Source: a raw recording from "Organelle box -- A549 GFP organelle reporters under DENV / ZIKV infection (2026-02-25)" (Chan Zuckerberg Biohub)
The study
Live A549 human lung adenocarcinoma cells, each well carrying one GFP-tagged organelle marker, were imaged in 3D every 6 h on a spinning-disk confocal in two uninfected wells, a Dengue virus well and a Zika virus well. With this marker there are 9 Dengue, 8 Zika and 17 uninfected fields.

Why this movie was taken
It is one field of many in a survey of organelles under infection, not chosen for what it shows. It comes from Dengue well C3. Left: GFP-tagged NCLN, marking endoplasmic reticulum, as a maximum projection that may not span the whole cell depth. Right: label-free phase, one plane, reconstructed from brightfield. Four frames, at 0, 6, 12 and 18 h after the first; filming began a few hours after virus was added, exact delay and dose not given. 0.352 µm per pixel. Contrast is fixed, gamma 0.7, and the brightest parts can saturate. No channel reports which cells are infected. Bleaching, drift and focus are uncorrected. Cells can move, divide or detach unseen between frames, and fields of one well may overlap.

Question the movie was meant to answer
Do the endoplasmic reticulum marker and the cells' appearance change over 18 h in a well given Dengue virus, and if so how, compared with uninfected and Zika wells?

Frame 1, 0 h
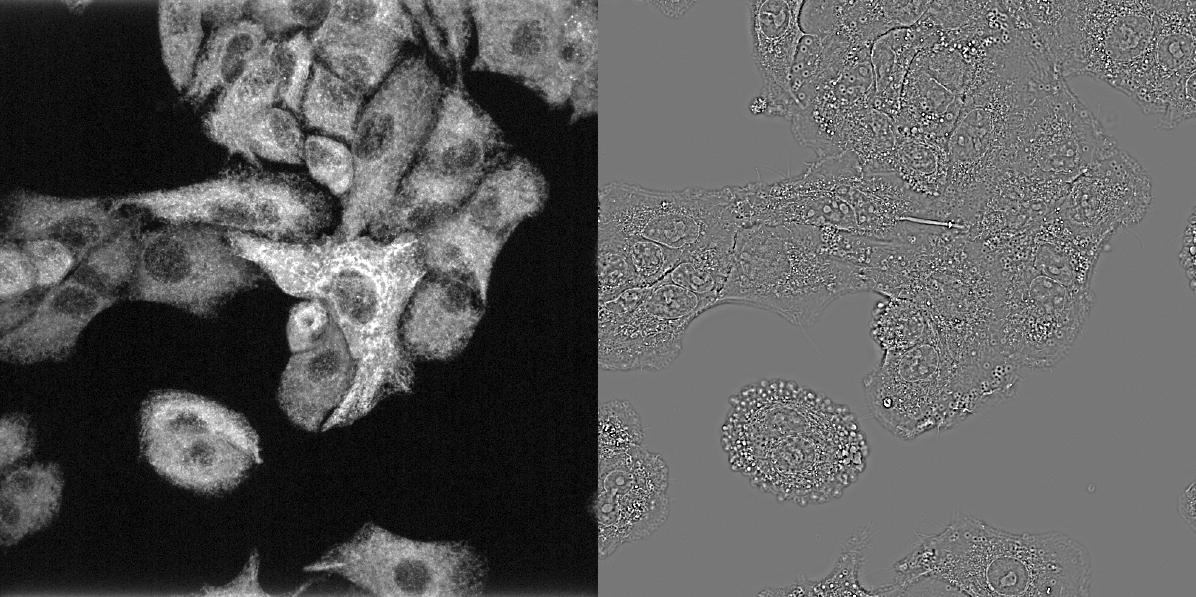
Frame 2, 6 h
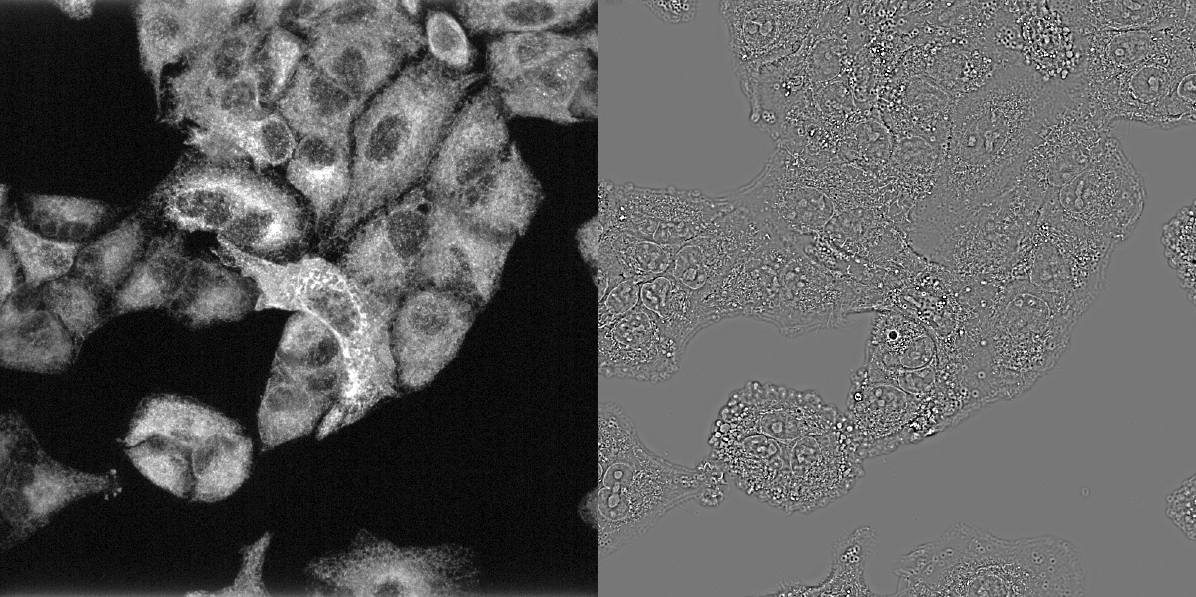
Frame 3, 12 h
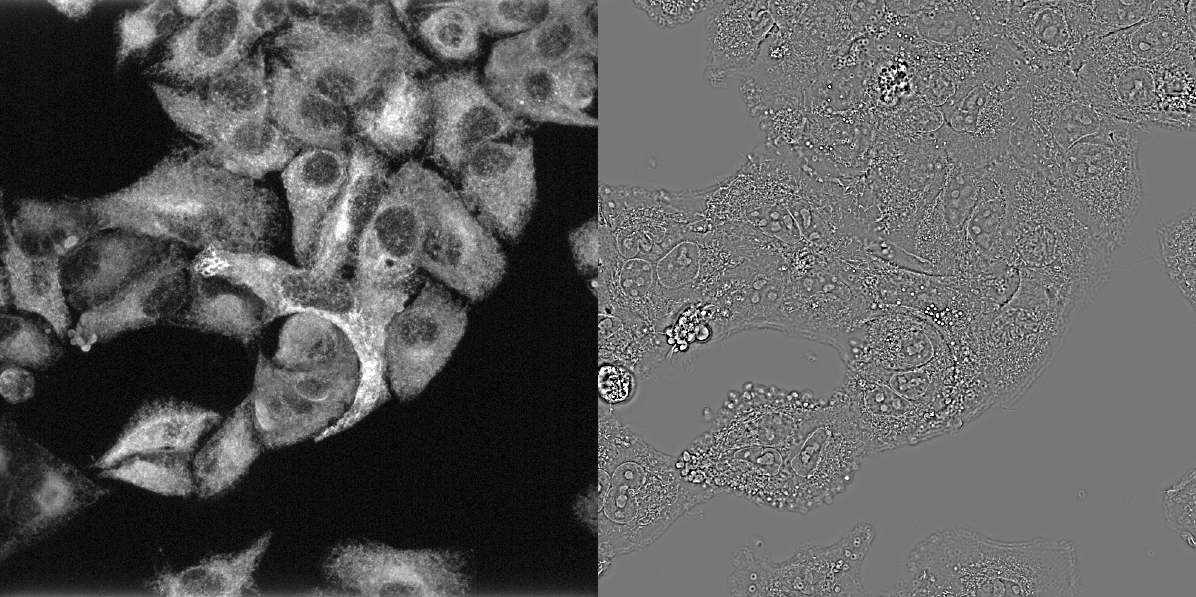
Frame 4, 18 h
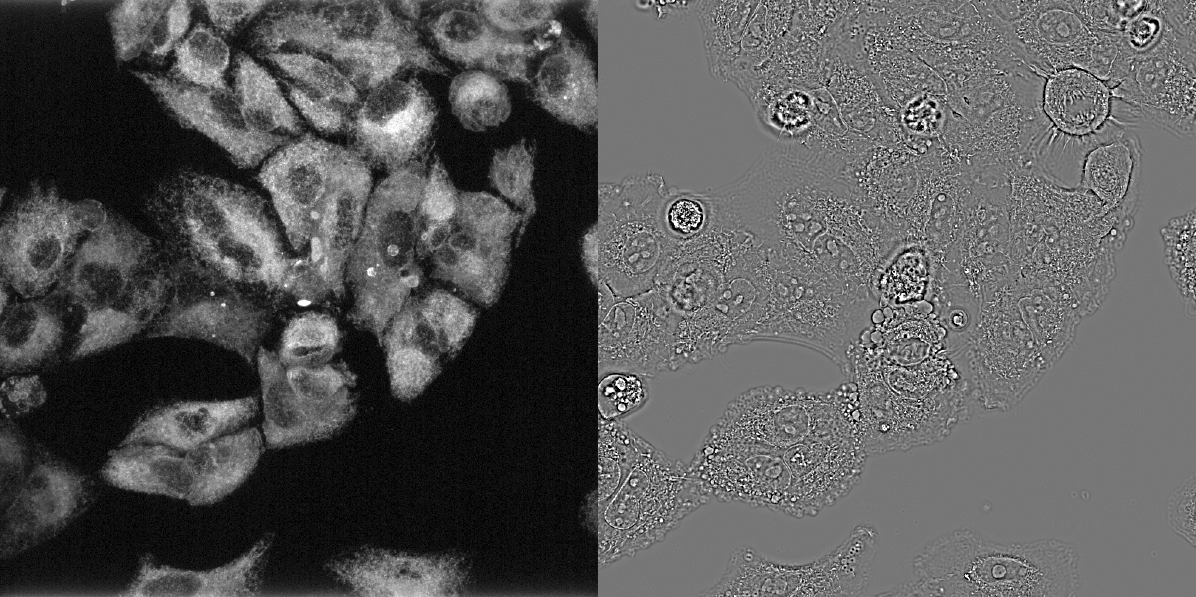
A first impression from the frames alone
One-sided juxtanuclear ER patch that grows early and then persists. In probably the same cell, NCLN forms a dense band beside the nucleus at 6 h, a larger patch at 12 h, and a patch still pressed on the nucleus at 18 h, while most neighbours keep an even ER. Persistence through reshaping argues against a passing contour. Flaviviruses are known to gather ER beside the nucleus, so this is the best candidate here for viral remodelling. A thick cell region, or ER drawn in around the centrosome and Golgi, could look the same. Identity across the 6 h gaps is inferred.

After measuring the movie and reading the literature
One-sided ER patch also occurs in uninfected cells
A bright clump of endoplasmic reticulum beside one nucleus is real at 12 and 18 h in a Dengue-treated well, but the 6 h clump probably belongs to a neighbouring cell, and similar clumps occur in uninfected cells, so this one cell does not show infection.

What would settle this cannot be run here: no channel shows virus, cell thickness or the Golgi. The question is therefore whether the pixels support the described patch and whether uninfected cells lack it.

A dense, one-sided pool of endoplasmic reticulum lies beside a nucleus in all three frames named, its brightest parts 2.1 to 2.6 times the cell median, and it survives shifts of the hand outline. One cell carries it from 12 to 18 h: 93% of jittered assignments keep that link. The 6 h patch very likely belongs to a different cell. It becomes the 12 h patch cell in under 1% of those assignments, while a large elongated neighbour with almost even ER does so in 71%. These figures depend on hand-marked nuclei, and phase texture did not help. Persistence is therefore shown for one cell over one interval, and early growth is not supported.

The same appearance occurs without virus. Strong patches were found in 3 of 3 uninfected fields. The two uninfected cells I measured, chosen because they were bright, were at least as concentrated as the seed. In one of them a one-sided pool seems to recur from 6 to 18 h, fading at the end.

Frequency points partly the other way. Strong patches were scored in 12 of 61 Dengue, 5 of 39 Zika and 4 of 80 uninfected peaks, and in 7 of 44 against 0 of 57 nuclei in an earlier montage. But scoring was semi-blind, cells recur, one well stands for each virus, and the earlier montage missed clear uninfected cases. Nine of the twelve Dengue hits came from another field. Automatic polarity was already somewhat higher in the virus fields at the first frame, and at 18 h the main field itself showed no excess. A difference between wells before infection acts is therefore possible.

The image is a maximum projection, so a thick or overlapping region could create or exaggerate the patch. If the elongated cell is the precursor, its footprint halved by 12 h, which would do this. Bleaching and drift would not.

Flaviviruses do gather ER beside the nucleus, in Dengue too, at a similar size and time (PMC10754076). Uninfected migrating cells also accumulate perinuclear ER (PMC9120458). The dataset has no paper.

I conclude that the 12 and 18 h patch is real and its cause open. Ordinary ER or thickness (about 50%) is slightly ahead of viral remodelling (about 40%), and the latter would repeat a published phenomenon. Blind scoring of thickness-corrected stacks with dsRNA staining over replicate wells would decide.

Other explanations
1. Viral concentration of ER (main replication compartment), about 40%.
FOR:
- Timing and size fit PMC10754076 (Zika compartments rise from 16 h, 50-300 µm²; Dengue similar).
- Shuffled montage, 12/18 h: strong in 7/44 nuclei in virus fields (two are the seed) against 0/57 uninfected; p=0.002, or 0.012 without the seed's two positives. Strong plus moderate: 16/44 against 7/57, p=0.008 (0.014).
- Second sample: 12/61 Dengue, 5/39 Zika, 4/80 uninfected; at 18 h 6/21, 2/8, 1/27.
- Patch counter at 18 h (threshold 1.75): DENV_7 17, ZIKV_7 12, against uninfected 8, 11, 10.
AGAINST:
- The main field is not distinct at 18 h: 9 patches; automatic polarity above 1.6 in 0/11 nuclei (seed missed), against 8-17% in uninfected fields, 38% DENV_7, 36% ZIKV_7.
- Polarity above 1.6 is already 22-30% in the three virus fields at 0 h, against 0, 0 and 22% uninfected, so a baseline well difference is possible.
- At 12 h the second sample is close for controls: 4/14, 3/13, 3/24.
- Scoring was only semi-blind, cells repeat, there is one well per virus, p values treat cells as independent, and the first montage missed strong uninfected cells. At least one Dengue hit is a punctate cell, and puncta were present at 0 h.

2. Two overlapping cells or early rounding, about 8%. A neighbour is rounding at 18 h; maximum projection could add the layers.

3. Bleaching, drift or display, about 2%. Contrast is within one frame.

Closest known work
Nearest: PMC10754076 (opened). Zika, and Dengue in its Figure S2, concentrate ER in large perinuclear main replication compartments. Same: ER marker, live imaging, juxtanuclear patch, similar size and timing. Differs: HeLa in the live-imaging captions read, RR-mNeonGreen marker, infection confirmed by viral proteins and dsRNA; 50.9% of ER in about 22% of cell area against 26.7% in controls (regions chosen differently from mine). Captions suggest Figures 1F and 2A show this.
PMC11915877 (opened): Japanese encephalitis virus NS1 concentrates perinuclear ER, including in A549.
PMC3366941 (opened): Dengue-2 enlarges ER by 12 h.
PMC9120458 (opened): uninfected migrating fibroblasts gather perinuclear ER.
Left as new: at most the NCLN marker in A549, unproven here.

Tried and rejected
- Phase correlation to register frames: GFP shifts up to about 9 px, phase shifts inconsistent; not used.
- Phase texture as an identity cue: looked supportive by eye, but measured local SD did not discriminate (elongated 26.3, small 33.7 at 6 h; 31.5 and 31.6 at 12 h; seed 25.9 at 18 h). Dropped.
- Patch counter also flags ordinary bright cytoplasm.
- Automatic polarity picks up cell edges and neighbours and misses the 18 h nucleus.
- First montage's 0/57 is not trustworthy, since its detector missed clear uninfected examples.
- Second montage: only 180 of 651 peaks scored; one cell may give several peaks.
- One uninfected outline (uninfected1_5) may include part of a neighbour.

